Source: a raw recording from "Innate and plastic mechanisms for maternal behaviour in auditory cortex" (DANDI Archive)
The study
The authors image calcium in excitatory or inhibitory auditory cortex neurons of female mice while playing pure tones, pup distress calls, or calls morphed faster or slower. They ask how much cortical sensitivity to pup calls is innate and how experience with pups and oxytocin shape it.

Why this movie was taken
It is one of many recordings made to compare call responses before and after co-housing. Mouse NV57 (C57BL/6) was a virgin female co-housed with a mother and litter while slowed pup calls were played; here she is imaged in vivo after she had begun to retrieve pups (the file's notes define this stage as 24 h after retrieval onset). Tempo-morphed pup calls, differing in the interval between syllables, are played; sound times are not stored. One grey two-photon panel shows a calcium indicator (type not recorded) in excitatory neurons; a cell brightens as calcium rises with firing. The clip is a 59.14 s excerpt (232 frames, about 0.26 s apart; raw frames 109-342 of 1220), with a 3-frame running mean (0.8 s), light smoothing, fixed contrast and gamma 0.7. Motion and bleaching are not corrected. Scale is not recorded. The excerpt was not chosen for its content and may be uneventful.

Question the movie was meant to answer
Do excitatory neurons change in brightness while tempo-morphed calls are played, and if so which cells and when?

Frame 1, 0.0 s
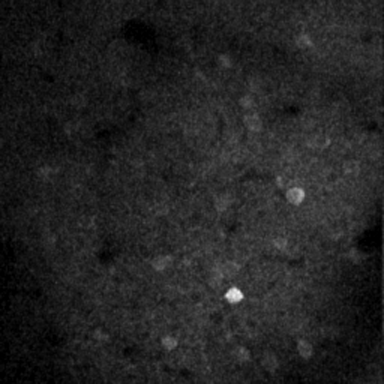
This is the auditory cortex of a living mouse, where excitatory neurons receive sound-driven input from the thalamus and from one another. When such a neuron fires, voltage-gated channels let calcium in. The indicator binds it and brightens within a fraction of a second, then fades over roughly a second or more as pumps clear the calcium, so brightness is a slow, indirect readout of spiking. The experiment asks whether these cells respond to pup calls with altered syllable timing now that this female, a former non-caregiver, retrieves pups; in other work, such experience, aided by oxytocin, reshapes cortical responses to calls.

At this moment the population looks mostly quiet: most visible somata barely exceed the diffuse glow of the neuropil, the mesh of dendrites and axons around them. Sparse firing is usual in the upper cortical layers. Two neurons stand out, a moderately bright round soma and a much brighter, angular one whose corners are probably the bases of dendrites. The brightest may be firing, but it may also express more indicator or be chronically calcium-loaded, as its evenly filled body, with no dark nucleus, could suggest. Only a later fall or rise can separate these. The dark gaps are probably blood vessels that exclude indicator.

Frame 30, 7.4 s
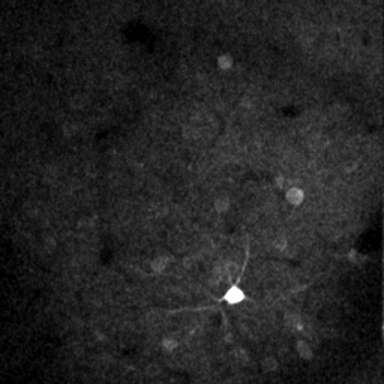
The angular neuron fires a strong burst near the end of this interval. Its calcium first ebbs over about 3 s, rises modestly near 4.9 s, dips again, then surges by 7.4 s until the soma saturates the display and several dendrites stand out. The dendrites did not grow: indicator already inside them brightened, probably as action potentials travelled back from the soma and opened voltage-gated calcium channels, though synaptic input may contribute. These swings show that the cell is active and argue against the chronic calcium loading I raised earlier; high indicator expression remains possible.

A second neuron, far across the field, brightens around 4.9 s and fades over the next 2.5 s, as expected when a brief burst ends and pumps clear calcium. Its rise coincides with the angular cell's smaller one, hinting at shared input, but it does not join the later surge. The bright round neuron stays steady, so its brightness reflects baseline rather than a response. Without sound times, none of this can be tied to a call.

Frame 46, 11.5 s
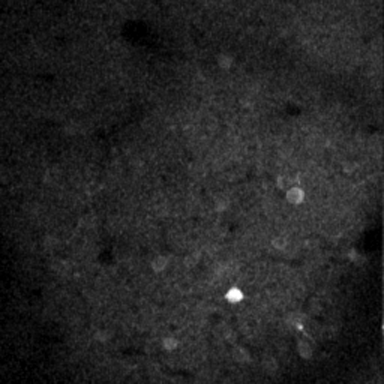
The angular neuron is recovering from its burst, with no sign of another strong one. Its dendrites fade from view within about 1.3 s, while the soma stays saturated longer and shows graded brightness again only towards 11.5 s. Thin dendrites have more membrane per unit volume, so pumps and exchangers can clear their calcium faster. They also hold less indicator and drop below the neuropil glow sooner, so the difference may partly reflect visibility. The soma seems smaller only because its glare recedes; the cell has not shrunk.

The dimmer round neuron far across the field, the one that fired near 5 s, keeps fading throughout, a slow tail that fits continuing calcium clearance. The bright round neuron stays steady.

Beyond the angular cell, a small bright spot with a fine process flares at about 9.7 s and again at 11.3 s. Its repeated rises and falls over 1–2 s look like calcium transients, probably in a dendrite or branch point of a cell whose soma is not clearly active.

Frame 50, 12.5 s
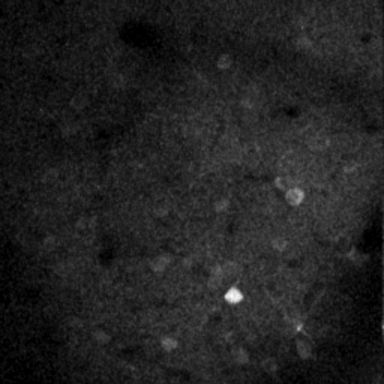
The network is briefly quiet: no neuron shows a convincing new burst, and the angular neuron goes on clearing calcium. Its soma dims by roughly a tenth over this second and shows more graded brightness inside. A short process at its apex is barely visible beside the fading soma and need not mean firing.

The small bright spot fades from its latest flare and then steadies, with fine processes now seen converging on it, so it is probably a dendritic branch point or a process crossing the plane. The bright round neuron and the thin rim of the cell beside it are essentially unchanged; their slight changes of shape are no larger than the photon noise.

The largest vessel's dark profile begins to broaden by 12.5 s. Dilation of that vessel or a slight movement of the brain could do this, and the movie does not separate them.

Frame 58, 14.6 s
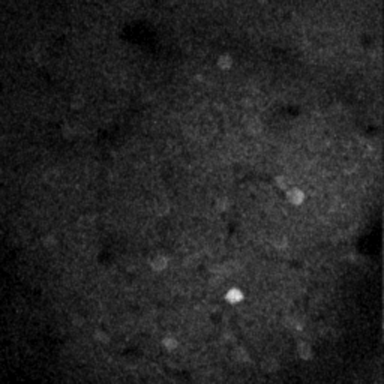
The dimmer round neuron far across the field probably fires a small burst. Its soma brightens from 12.5 to about 13.3 s, then fades over roughly the next second, as expected when calcium enters during spiking and is then cleared. Its peak is less than half the size of its rise near 5 s.

The angular neuron does not simply keep dimming. Its decline halts and reverses slightly near 13.1 s before resuming, a rise of about a tenth that may mean a few extra spikes. The two cells also rose together near 5 s, so shared input is possible, but this second coincidence rests on a very small change.

The bright round neuron stays steady, with its fine texture varying only as photon noise would. The small bright spot and its fine processes fade after about 13 s.

The angular neuron remains bright some 7 s after its burst. Heavy calcium loading, calcium buffering by abundant indicator, or continued low-rate firing could each prolong its recovery; the small reversal favours some continued firing.

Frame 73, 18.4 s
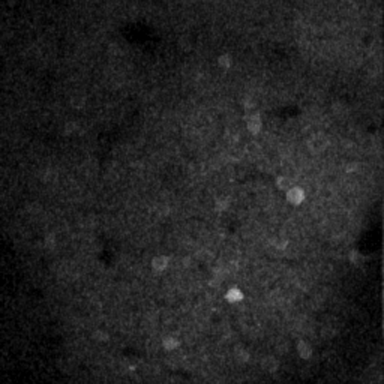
A previously near-invisible neuron fires what is probably a strong burst. At 14.6 s its soma blends into the neuropil; by 15.4 s it is bright, with a long process arching past a small vessel and a short stub on its opposite side. The long process is probably a dendrite filled with calcium by back-propagating spikes. Neighbouring quiet cells barely change at onset, so firing explains this better than a depth shift. The cell shows how much a silent neuron's anatomy can be hidden until calcium rises.

The soma stays bright until about 17.2 s, longer than one brief burst might produce, so spiking may have continued. The process then drops out by 17.9 s and the soma is faint by 18.4 s, the order expected as calcium is cleared.

The angular neuron pauses in its decline and rises by about a tenth, from 14.8 to 15.6 s, while this cell is turning on, then dims faster. A few extra spikes would explain that small bump. The bright round neuron stays steady, so the strong activity is confined to one cell. Whether a call drove it is unknown.

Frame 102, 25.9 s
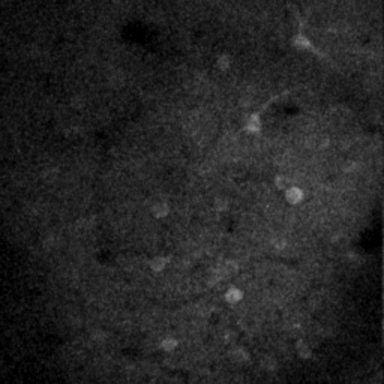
The neuron whose process arches past the small vessel fires again, probably after several quiet seconds. It sinks into the neuropil by 19.7 s, reappears with the same process at 24.6 s and is clearly brighter by 25.9 s. The return of the same anatomy supports repeated calcium entry into soma and dendrite.

A second, previously hidden neuron near the field's edge lights up from about 25.1 s, with processes leaving opposite sides of its soma, so it probably fires too. A third soma, in mid-field above the ring-like cell near the angular neuron, emerges at 25.6–25.9 s. The bright round neuron stays steady, so a depth shift is a poor explanation. This is the closest thing yet to joint activity: three cells start within about 1.5 s, though one after another. Shared input, perhaps a call, is only a guess.

The angular neuron dims until about 24.6 s and then turns up slightly by 25.9 s. The outer part of its soma brightens while its centre does not, as would happen if calcium entered the cytoplasm first, so it may be starting to fire as well.

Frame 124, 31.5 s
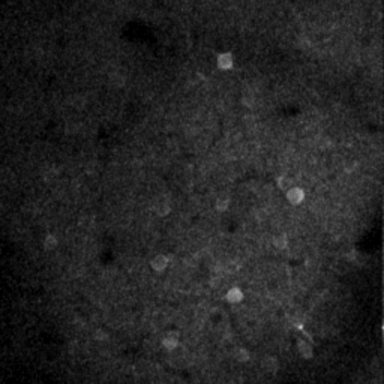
Activity first broadens, then passes to another cell. The angular neuron brightens by about two thirds between 25.9 and 26.9 s and again, less strongly, near 29.4 s, each time fading afterwards; no long dendrites show, so these are probably small bursts. The mid-field soma peaks at about 26.4 s, alongside the first. The neuron beside the small vessel and the one near the field's edge dip together near 27.1 s, brighten together near 27.9 s, then lose their processes and sink toward the neuropil. Their paired second rise hints at shared input, though it is a single case.

The dimmer round neuron between the edge cell and the largest vessel then fires: it is faint at 30.5 s but sharply outlined and bright by 31.5 s. This is the same cell that fired near 5 and 13 s. The small bright spot and its thin process flare with it, as they did near 5 s, so the two may share input. The bright round neuron stays steady.

A short process in mid-field flares from about 29.2 to 30.2 s without a matching soma, perhaps a dendrite of a cell outside the plane. A call could have driven any of this, but nothing here shows that.

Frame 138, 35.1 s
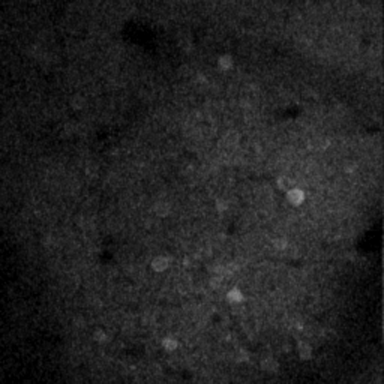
The neuron that lit up by 31.5 s now recovers: its square-edged soma stays bright at 32.0 s, dims clearly by 32.8 s and is faint by about 34 s. A fall over 1–2 s fits calcium clearance once spiking stops. A small soma at the far side of the field and the bright spot with its thin process also fade by about 33 s.

A neuron right next to the angular cell fires weakly. Its diffuse soma brightens at about 32.0–32.5 s, with an intense spot on it and processes running out beside it, then returns to baseline within about half a second. Soma, spot and processes rise together, so they probably belong to one cell filling briefly with calcium, rather than to local axons.

The angular neuron dims slowly throughout, with no new burst. The bright round neuron stays steady and the rim of its neighbour is unchanged beyond photon noise, so the fading elsewhere reflects calcium clearance rather than a change of imaging depth. No soma fires strongly here, which fits the sparse, staggered pattern so far.

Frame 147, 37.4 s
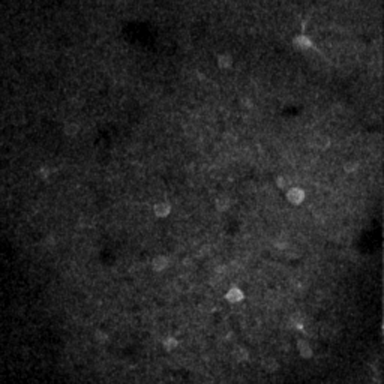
A neuron near the field's edge fires what is probably a burst, most likely the edge cell active around 26 s. At 36.4 s its thin processes stand out while its soma is still faint; by 36.9 s the soma is bright, with a forked process on one side and a tapering one on another. Thin dendrites have little volume, so back-propagating spikes can raise their calcium quickly. Dendritic input could also come first, but the 0.8 s averaging blurs that order.

The small bright spot flares with its fine processes at about 36.4 s, then weakens by 37.4 s. This near-coincidence hints at shared input, though chance could produce it.

By 37.4 s two more cells turn on. The mid-field soma above the ring-like cell brightens into a crescent around a darker interior, probably its nucleus. The angular neuron gains a bright rim while its centre stays at its earlier level, so calcium is probably entering the cytoplasm as a burst begins and has not yet risen in the nucleus. The bright round neuron shows no clear rise, so these are changes in particular cells rather than a change of imaging depth.

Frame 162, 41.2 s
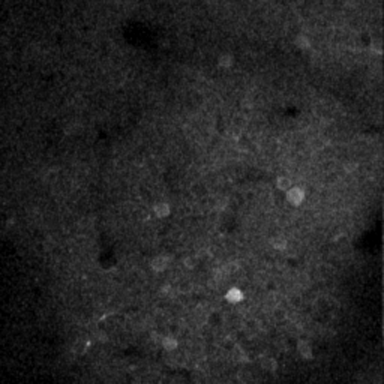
The angular neuron fires its second strong burst, about 30 s after the first. Within half a second its soma goes from graded to saturated, and paired upper dendrites and branching lower ones fill with calcium, probably through back-propagating spikes. Most dendrites are gone by 38.7 s, while the soma dims gradually and shows graded brightness again by about 40–41 s, sooner than last time, perhaps because fewer spikes loaded it. Clearing calcium and firing again shows the cell is responsive, not chronically overloaded.

The mid-field soma rises with this burst and peaks at about 37.9 s; it also rose with the angular cell's smaller event near 26 s. The edge cell peaks at about 37.6 s. Both then fade over the next 1–2 s. Three cells active within about a second is stronger evidence for shared input, possibly a call, but chance remains possible. The bright round neuron does not join.

By 41.2 s the mid-field soma brightens again, this time without the angular cell, and small spots and thin processes light up across the field without bright somata, perhaps dendrites or axons of cells outside the plane.

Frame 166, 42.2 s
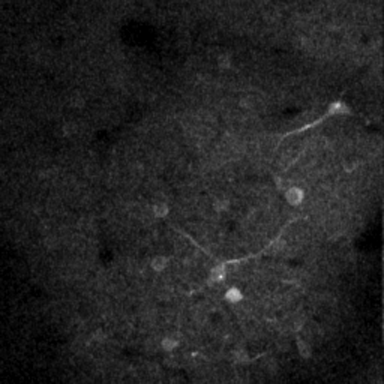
Two neurons that had been inconspicuous probably fire almost together, filling long dendrites with calcium. One lies on the far side of the small vessel from the cell active around 15 and 25 s, and is a different neuron: that cell stays dark here. The new cell's single long process emerges faintly by 41.5–41.7 s; process and soma are bright by 42.2 s. The other, right next to the angular neuron, is probably the cell that fired weakly near 32 s. It brightens from about 42.0 s, and by 42.2 s long dendrites run out from it in different directions. Back-propagating spikes would explain soma and dendrites brightening together. An intense spot on its soma brightens with it, so the spot is probably part of the same cell, such as a dendrite leaving the soma.

The near-coincident rises, separated by a lag the 0.8 s averaging leaves uncertain, suggest shared input, but a call remains unproven. The angular neuron holds steady and then dims slightly, so it does not join.

The bright round neuron does not brighten. The largest vessel's dark profile starts to broaden, so slight movement or vessel dilation may be under way, but neither would light up two whole dendritic trees.

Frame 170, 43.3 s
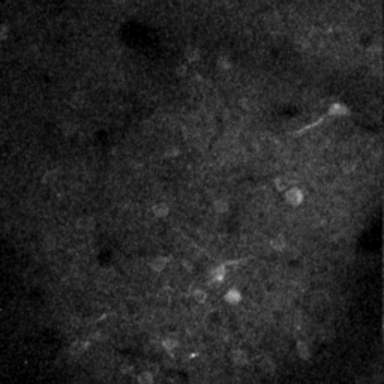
Both neurons that lit up together have stopped strong firing or nearly so, and their dendrites lose signal before their somata. The cell across the small vessel peaks around 42.5 s and the one next to the angular cell around 42.8 s. The latter's longer dendrite then fades from the far end, leaving only the stretch near the soma by 43.0–43.3 s, while the opposite one thins to a trace. The process of the cell across the vessel likewise shortens from 42.8 s while its soma stays bright. Thin distal branches clear calcium quickly and probably received less from back-propagating spikes, so this order fits recovery. The intense spot on the soma dims as that soma does, consistent with the same falling calcium.

Meanwhile a small ring-like soma on the angular cell's other side appears at 43.3 s, where there was only dark tissue a moment before. It is probably beginning to fire, its dark centre being the nucleus. A few other small somata and bright spots, unseen earlier, also appear. The largest vessel's profile is broader than before, so slight movement in depth could contribute to what comes into view. The angular neuron shows no new burst.

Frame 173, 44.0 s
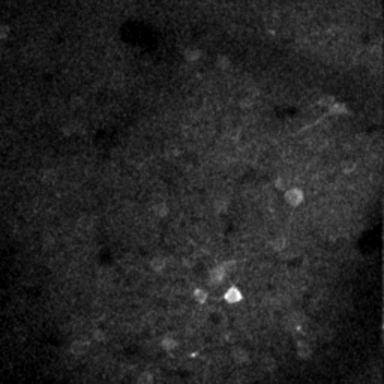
The angular neuron begins a third strong burst, only about 6 s after its second. Its soma is still moderately bright at 43.8 s, but by 44.0 s it brightens sharply, with an intense rim, a greyer centre and faint dendrites at its apex and one lower corner. The centre is probably the nucleus, where such indicators are usually sparse and calcium rises later than in the cytoplasm. The same rim marked the start of the last burst.

The ring-like neighbour beside it turns on slightly earlier, rising strongly from 43.3 to 43.8 s and keeping its dark centre, so it probably fires too. Shared local input is possible, but the 0.8 s averaging leaves the lag uncertain. A second small ring-like soma far across the field, beside the dimmer round neuron, brightens at 43.3–43.8 s as well.

Meanwhile the two cells active around 42 s keep dimming, consistent with calcium clearance. The bright round neuron stays steady, so a depth shift alone explains the new rises poorly.

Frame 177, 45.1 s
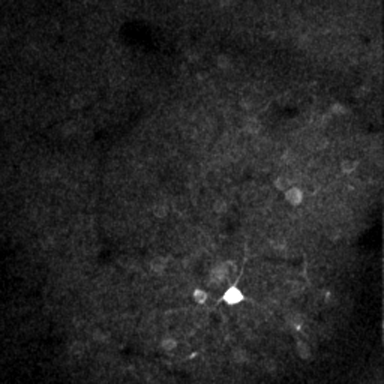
The angular neuron's third burst reaches full strength, and calcium fills its dendritic tree. Its pale centre is lost as the soma saturates by 44.5 s, completing a burst that began at the rim. An upper dendrite, one at the lower corner and a long lateral one emerge together, as expected if back-propagating spikes invade all of them. The lateral branch fades by 45.1 s while the upper one stays clear. It may be thinner and clear calcium faster, or lie less fully in the plane.

At 44.5–44.8 s that lateral branch runs toward the small bright spot, which flares at the same time, so the spot could lie on this cell's dendrite. But continuity is not proven, and the spot has also flared when this cell was not bursting. A separate vertical process and another small spot brighten without visible somata.

The ring-like neighbour fires on: it brightens further, to its peak at 45.1 s, still with a dark centre. The cell across the small vessel, active around 42 s, loses its process by 44.8 s while its soma fades, consistent with recovery.

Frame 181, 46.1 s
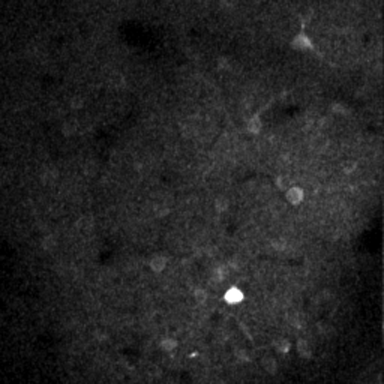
Two neurons probably fire as the angular cell's third burst ends. The cell beside the small vessel comes first, after some 15 quiet seconds: its arching process re-emerges by 45.3 s and its soma sharpens by 46.1 s, though the rise is modest. Then a soma near the field's edge, by its forked and tapering processes probably the cell active around 26 and 37 s, appears at 45.6 s and brightens by 45.8 s. These two were also active together around 25–28 s, hinting at shared input.

The angular neuron loses its dendrites by about 45.8 s while its soma stays saturated, repeating the recovery order of its earlier bursts. The ring-like neighbour has lost most of its signal by 46.1 s, halving in about 0.8 s. That matches the decay of several other cells here, so stopped firing and calcium clearance are enough to explain it.

Below the angular cell an oblique process and a small bright spot beyond it light up together at about 46 s. They probably belong to another neuron becoming active. The bright round neuron does not brighten.

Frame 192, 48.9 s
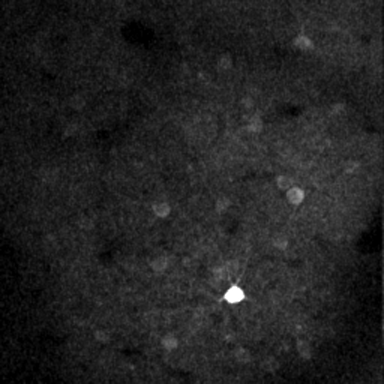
The angular neuron fires a fourth burst before clearing the calcium from its third. Its soma dims slightly and shows graded brightness at its base by 47.6–47.9 s. Short processes then emerge at the apex and a lower corner by 48.4 s, and by 48.9 s the soma is saturated again with paired upper dendrites visible. This pair also appeared in the first two bursts, so back-propagating spikes probably refill the same branches. Burst onsets are now only about 4–7 s apart, after a gap of some 30 s with only small events, suggesting greater drive or excitability; a call-related cause is unproven.

The mid-field soma brightens with this burst, from about 47.9 to a peak at 48.4 s. It is the cell that rose with the angular neuron near 26 and 37.5 s, so this third coincidence makes shared input to the two more likely, though it also fired without the angular cell near 41 s.

The cell beside the small vessel brightens further, with a clear process and soma at 47.6–47.9 s, which strengthens the case that it was firing. It loses the process by 48.4 s and its soma fades, as the angular cell's burst begins. The edge cell fades from about 46.6 s, consistent with clearance.

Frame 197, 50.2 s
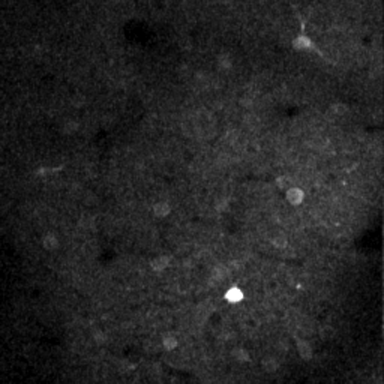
The angular neuron's fourth burst is already winding down. Its paired upper dendrites fade first, leaving one short stub by 49.7 s and a trace at 50.2 s, while the soma stays saturated. This is the same recovery order as in its earlier bursts.

A neuron near the field's edge then probably fires. Its forked and tapering processes suggest it is the edge cell seen around 37 and 46 s. Its soma is dim at 49.4 s, brightens by 49.9 s, and by 50.2 s processes stand out on opposite sides, consistent with back-propagating spikes. The two cells therefore look sequential here, which gives little support for a shared trigger. The cell beside the small vessel, the edge cell's partner a few seconds ago, does not join.

From about 49.7 s, a short process and a faint soma emerge at the opposite side of the field, and small bright spots appear around the bright round neuron and angular cell. They are probably active dendrites or axons and one weakly firing cell. The round neuron itself does not brighten, and the rim of its neighbour varies only as photon noise would.

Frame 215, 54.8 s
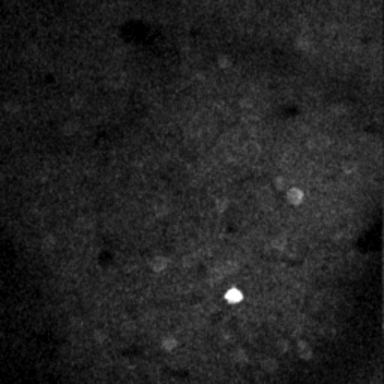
The angular neuron fires a fifth strong burst, about 4 s after its fourth. Its soma has dimmed to graded brightness by 51.7 s. By 52.5 s it is saturated again, with an upper dendrite and branches at both lower corners filled, as back-propagating spikes would do. The dendrites shorten by 53.3 s and are nearly gone by 54.0 s, while the soma stays saturated to 54.8 s: the usual recovery order. Its last four bursts have come at short, roughly shrinking intervals, so drive or excitability may be rising. Regular call playback is one possible cause, intrinsic bursting another.

The edge cell stays active until about 50.9 s, then loses its processes by 51.7 s and sinks into the neuropil, so it again precedes the angular cell rather than joining it.

At 50.9 s an oblique process lights up below the angular neuron while that cell is dimming, so it probably belongs to another cell. It may lead to a nearby soma with an intense spot that brightens at the same moment and fades by 52.5 s. The bright round neuron stays steady.

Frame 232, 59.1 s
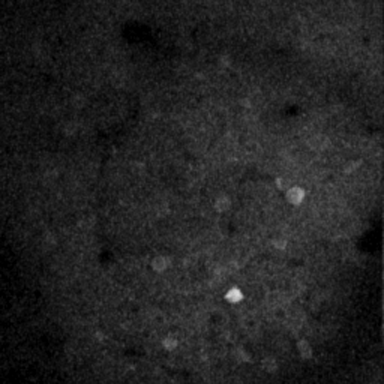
The angular neuron spends this stretch recovering from its fifth burst and does not fire another strong one. Its soma is still saturated at 55.6 s, shows graded brightness by about 56.8–57.6 s and dims more slowly to 59.1 s, with no dendrites refilling, as expected while pumps and exchangers clear calcium. More than 6 s have passed since that burst began, so the shortening intervals I noted have not continued. A transient cluster of bursts now fits better than steadily rising drive or excitability.

The cell beside the small vessel returns weakly: its arching process is just visible near 55.5 s and its soma stays faintly raised until about 58 s, probably a few spikes. The small bright spot flares with fine processes near 56.3 s and fades soon after, without a clearly firing soma, so it remains most likely a dendrite. The bright round neuron stays steady, and its neighbour's rim flickers no more than photon noise would make it.

Overall, a minority of the excitatory neurons fire, some repeatedly and mostly at staggered times, while most visible somata stay quiet. Without sound times, the movie cannot show whether tempo-morphed calls drove them.

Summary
Excitatory neurons in the auditory cortex fire when synaptic input is strong enough. Calcium then enters through voltage-gated channels, the indicator brightens, and pumps and exchangers restore the baseline. Here, roughly ten cells brighten clearly, some repeatedly, while most visible somata stay near the neuropil glow.

The angular neuron bursts near 7.4 s, has only small events for about 30 s (the clearest at 26–27 and 29 s), then bursts near 37.5, 44, 48.5 and 52.5 s. Each time its soma saturates and dendrites appear, probably through back-propagating spikes; the dendrites fade before the soma. At the later bursts its rim brightens before its centre, as if calcium reached the nucleus last. By 59.1 s it is again graded and without long dendrites.

Other cells probably fire at staggered times: the dimmer round neuron far across the field (about 5, 13 and 31.5 s), the cell beside the small vessel (about 15, 25–28 and 45–48 s, weakly near 55 s), the edge cell (about 26, 28, 37, 46 and 50.5 s) and a mid-field soma (about 26, 38, 41, 48 and 51 s). Around 42–45 s several cells have their only strong event: one across the small vessel, one next to the angular cell (weakly active at 32 s too) and a small ring-like neighbour. The bright round neuron stays steady throughout. Lateral movement is under a pixel or so and no large, sudden depth shift was found, but small ones, for example around 43 s, cannot be excluded.

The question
The movie answers this partly. Some excitatory neurons clearly change brightness. The angular neuron is the firmest case: graded at 41.2 s, saturated with dendrites at 45.1 s, graded again at 59.1 s. The other cells named above also change clearly, at the times given, while the bright round neuron does not. Near-coincident activity near 5, 26, 37 and 42 s hints at shared input.

The movie cannot show whether calls caused any of this, or whether one tempo was preferred, because sound times are missing. Nor does it show an effect of maternal experience, since one clip of one stage offers no matched comparison.

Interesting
1. The angular neuron fires four bursts in about 15 s after 30 s with only small events. This could mean a spell of stronger drive, repeated sounds or intrinsic bursting. In other work, about 5% of upper-layer auditory cortex cells fire prolonged high-rate bursts to a trained sound (PMC7459331), but nothing here shows this cell is one of them. I am confident of the cluster, not its cause. Aligning the full recording to sound times and comparing it with silence would test this.

2. Different dendrites stand out in different bursts: paired upper branches in the first, second and fourth, a long lateral branch in the third. In other work, spikes fail to raise calcium in some branches of upper-layer pyramidal cells but not in their sisters (PMC8979587), so branch differences are plausible. Faint signal or a small depth change could do the same, so confidence is low. Fast volumetric imaging with a calcium-independent structural marker would separate these.

3. The mid-field soma rises with the angular neuron near 26, 37.5 and 48 s, more often than shifting one trace in time would predict, yet each also fires without the other (41 and 51 s; 44 and 52.5 s). They might share some input; confidence is modest, with so few events and several pairs compared. The vessel and edge cells overlap near 26–28 and 46 s, but not more than chance. Correlations across all 1220 frames, tested against time-shifted traces, would settle both.

